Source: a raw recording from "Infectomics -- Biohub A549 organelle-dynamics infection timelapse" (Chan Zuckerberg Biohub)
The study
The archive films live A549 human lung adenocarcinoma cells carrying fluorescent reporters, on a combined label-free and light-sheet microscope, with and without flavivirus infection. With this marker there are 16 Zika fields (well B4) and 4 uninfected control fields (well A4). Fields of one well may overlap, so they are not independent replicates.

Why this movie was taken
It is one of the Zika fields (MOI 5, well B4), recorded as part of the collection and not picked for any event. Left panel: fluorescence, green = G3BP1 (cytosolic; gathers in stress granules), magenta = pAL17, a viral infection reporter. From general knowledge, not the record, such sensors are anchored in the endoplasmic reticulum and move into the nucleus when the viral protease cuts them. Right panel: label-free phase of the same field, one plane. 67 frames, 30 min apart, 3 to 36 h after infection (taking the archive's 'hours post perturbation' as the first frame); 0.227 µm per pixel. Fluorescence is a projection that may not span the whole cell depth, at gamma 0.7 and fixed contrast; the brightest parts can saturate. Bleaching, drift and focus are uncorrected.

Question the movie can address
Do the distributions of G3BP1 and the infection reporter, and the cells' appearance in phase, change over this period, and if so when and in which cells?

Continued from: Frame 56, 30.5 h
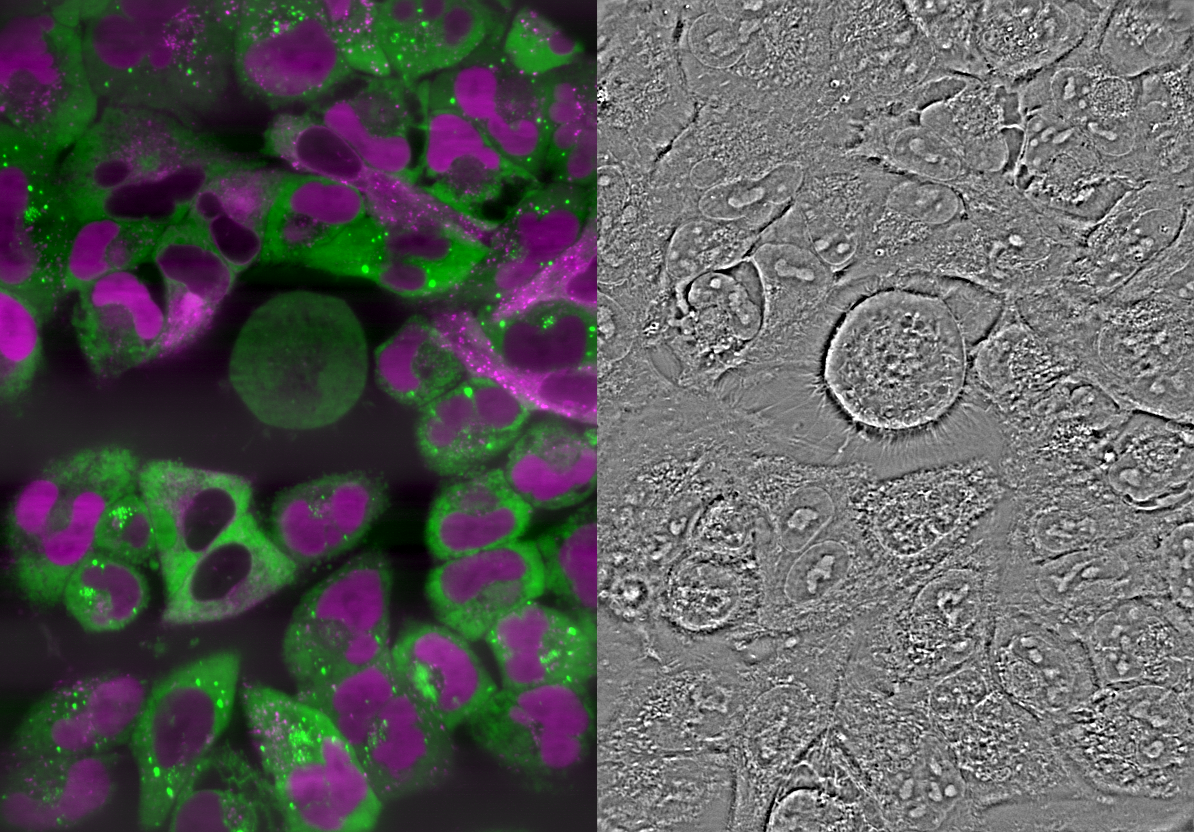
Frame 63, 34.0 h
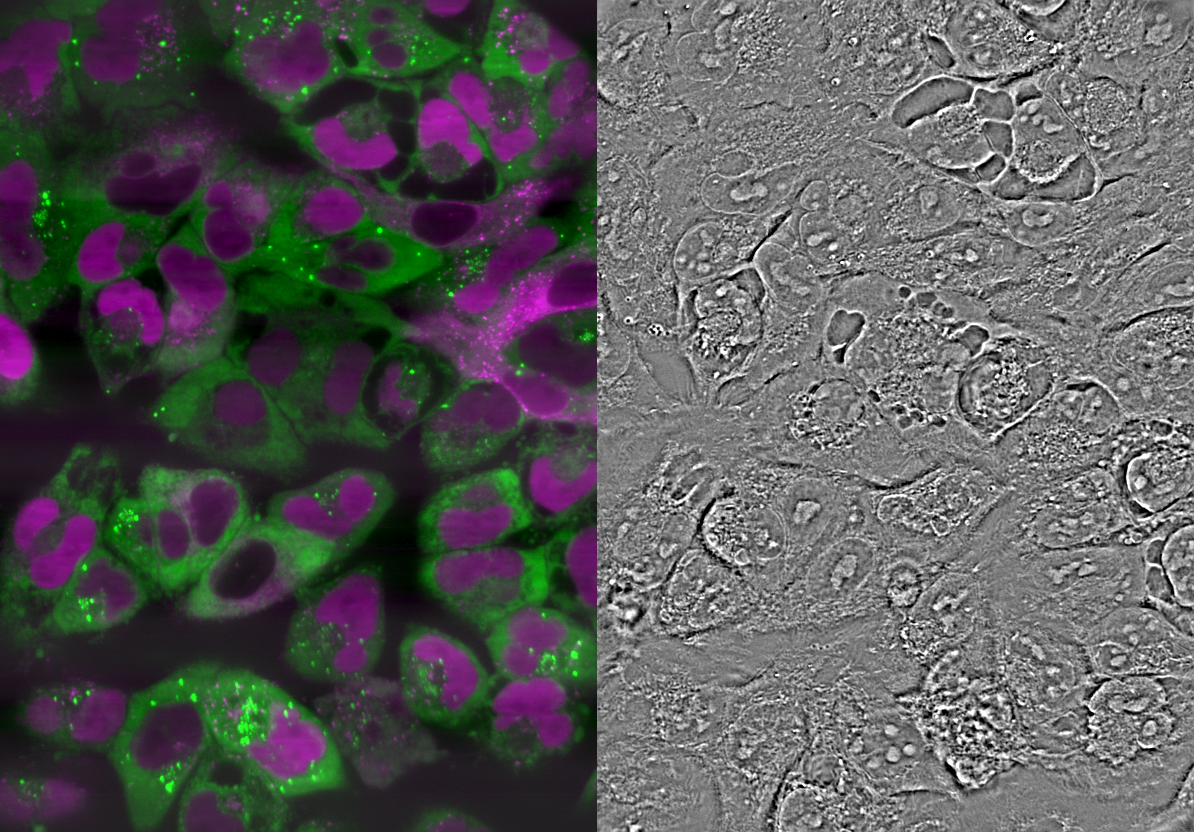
The central binucleate cell completes an abnormal, probably tripolar mitosis. At 31.0 h a Y-shaped zone excludes G3BP1, as chromosomes on a multipolar plate would. By 31.5 h the cell splits into three lobes, but at 32.0 h the upper and lower-right lobes share one cytoplasm. Cytokinesis therefore yields a cell with one nucleus and another with two, probably because one furrow failed or regressed. Their nuclei regain reporter by 33.0 h, G3BP1 stays diffuse, and new vacuoles appear in the binucleate product.

Reporter also reaches nuclei that had stayed dark. In the upper right daughter of the bright pair it roughly doubles between 30.5 and 34.0 h, as late protease activity would cause, while the lower right daughter stays dark. Over the same hours its compact, granule-bearing left neighbour pushes a rounded lobe, then its nucleus, into the space this cell occupied; overlap, cell-in-cell entry and fusion cannot be separated.

Between 32.5 and 33.0 h a lower cell with strongly reporter-positive nuclei turns coarsely blebbed and then loses most reporter and G3BP1, suggesting membrane rupture and a second probable death.

Compartments excluding both markers keep expanding in the upper-right reporter-positive cells, return around the nucleus of the cell right of the dividing one by 33.0 h, and open in the cell left of the bright pair. Zika's paraptosis-like ER vacuolation (PMC7508361) fits, but endolysosomal swelling or trapped fluid remains possible.

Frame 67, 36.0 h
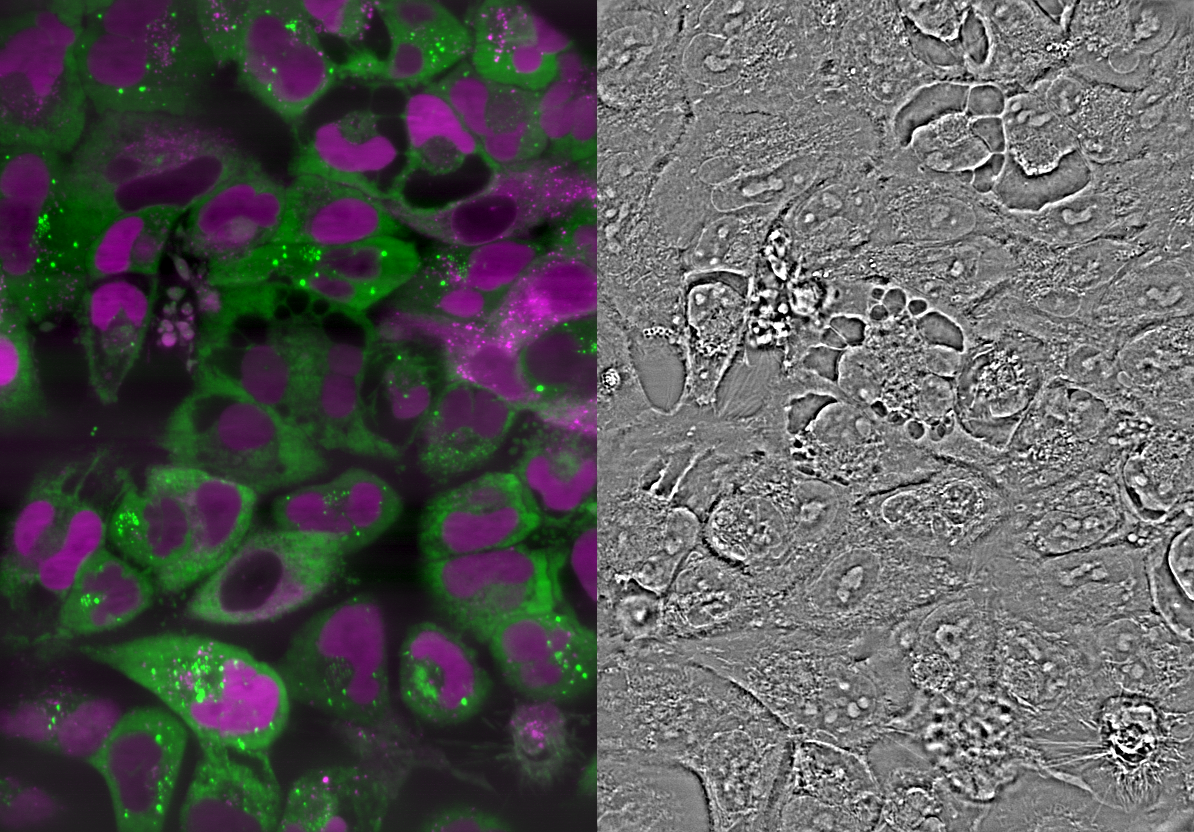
Two more reporter-positive cells die, in different ways. The cell upper-left of the binucleate product blebs at 34.5 h and by 35.0 h has broken into refractile bodies that still hold reporter, as in apoptosis, where fragments stay membrane-bound. A lower-right cell collapses by 34.5 h into a rough remnant tethered by retraction fibres and abruptly loses nuclear reporter and G3BP1. This resembles the two earlier probable deaths and suggests membrane rupture.

Meanwhile late converters appear. The nucleus of the fragmenting cell's upper neighbour brightens by about half between 34.0 and 35.0 h, and the upper right daughter of the bright pair keeps gaining nuclear reporter to 36.0 h. The lower right daughter stays dark and free of vacuoles, so a uniform background rise is unlikely.

Vacuoles that exclude both markers multiply around the binucleate product and expand beside the nucleus of its single-nucleus sister by 36.0 h. Both keep bounded nuclei and diffuse G3BP1, so the swelling is sublethal so far. The large compartments in the upper-right cells persist without lysis.

The left daughters of the bright pair keep their foci, and foci strengthen again in and beside the strongly expressing cell above the binucleate product. All four probable deaths followed nuclear reporter gain, consistent with advanced infection, but many reporter-positive cells survive.

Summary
G3BP1 reports translational stress by condensing into stress granules. The infection reporter should leave ER membranes for the nucleus once viral protease cuts it. From 3 to 11 h the A549 cells mainly migrated and closed gaps, with diffuse G3BP1 and no sustained nuclear reporter gain. Nuclear reporter rose modestly in some cells by 13 h and was strong in many by 23.5 h; some nuclei stayed dark until about 31 h before gaining it, and a few never did. Stress granules formed from about 14 h in a top-edge cell and at 15 h in the central binucleate cell, which dissolved them by 17 h; others kept them for many hours. Meanwhile many cells divided, and reporter dispersed at envelope breakdown and re-entered daughter nuclei, as a soluble pool would. Large marker-excluding compartments opened from about 22 h, closed again in three cells, and became widespread after 30 h. Four probable deaths followed nuclear reporter gain, at about 25, 33, and 34.5–35 h (two). Most cells remained intact at 36 h.

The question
Yes for timing and place: all three readouts change, unevenly among cells. The median nuclear-to-perinuclear reporter ratio is about 0.7 to 15 h, 1.1 at 21 h and 1.8 at 24 h, then varies. G3BP1 is largely diffuse until granules appear at 14–15 h, first in upper and central cells, then in lower and bright-pair daughter cells. Phase shows mitotic rounding at 16 h, compartments around nuclei from 22 h, then fragments and tethered remnants by 36 h. In three uninfected fields that ratio stays near 0.4–0.8, and I saw no clear granules or comparably large compartments in the sampled frames, whereas a second Zika field shows all three. This links these changes to infection, with the limit of one well per condition. Rounded or fragmenting cells also occur in the uninfected fields, so the four deaths cannot be assigned to Zika.

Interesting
1. Stress granules are separable from both nuclear reporter and prompt death: one cell dissolved them within about two hours, while another's weakened by about a third and then recovered. Cells may recover translation, or the virus may suppress granules; in other work Zika disrupts arsenite-induced granules (PMC6613768). I am confident of the reversibility in the binucleate cell, not the cause. Co-imaging a translation reporter and staining dsRNA and phospho-eIF2α, with PKR knockout, would test this.

2. Marker-excluding compartments around nuclei are reversible: one grew to about 160 µm² over four hours and was gone within 30 min. Paraptosis-like ER swelling (PMC7508361) is plausible; endolysosomal swelling, or fluid trapped outside a retracting cell, remains possible. Confidence in the mechanism is low. ER-lumen, LAMP1 and plasma-membrane markers with electron microscopy would distinguish these.

3. The binucleate cell, after granules and nuclear reporter gain, underwent a probably tripolar division at 29–32 h, leaving one mononucleate and one binucleate product. Extra centrosomes from its existing binucleate state are the likeliest cause, so infection need not be involved. I am fairly sure of the outcome, less of the spindle. Centrosome and chromatin labels, comparing binucleate cells with and without virus, would test it.

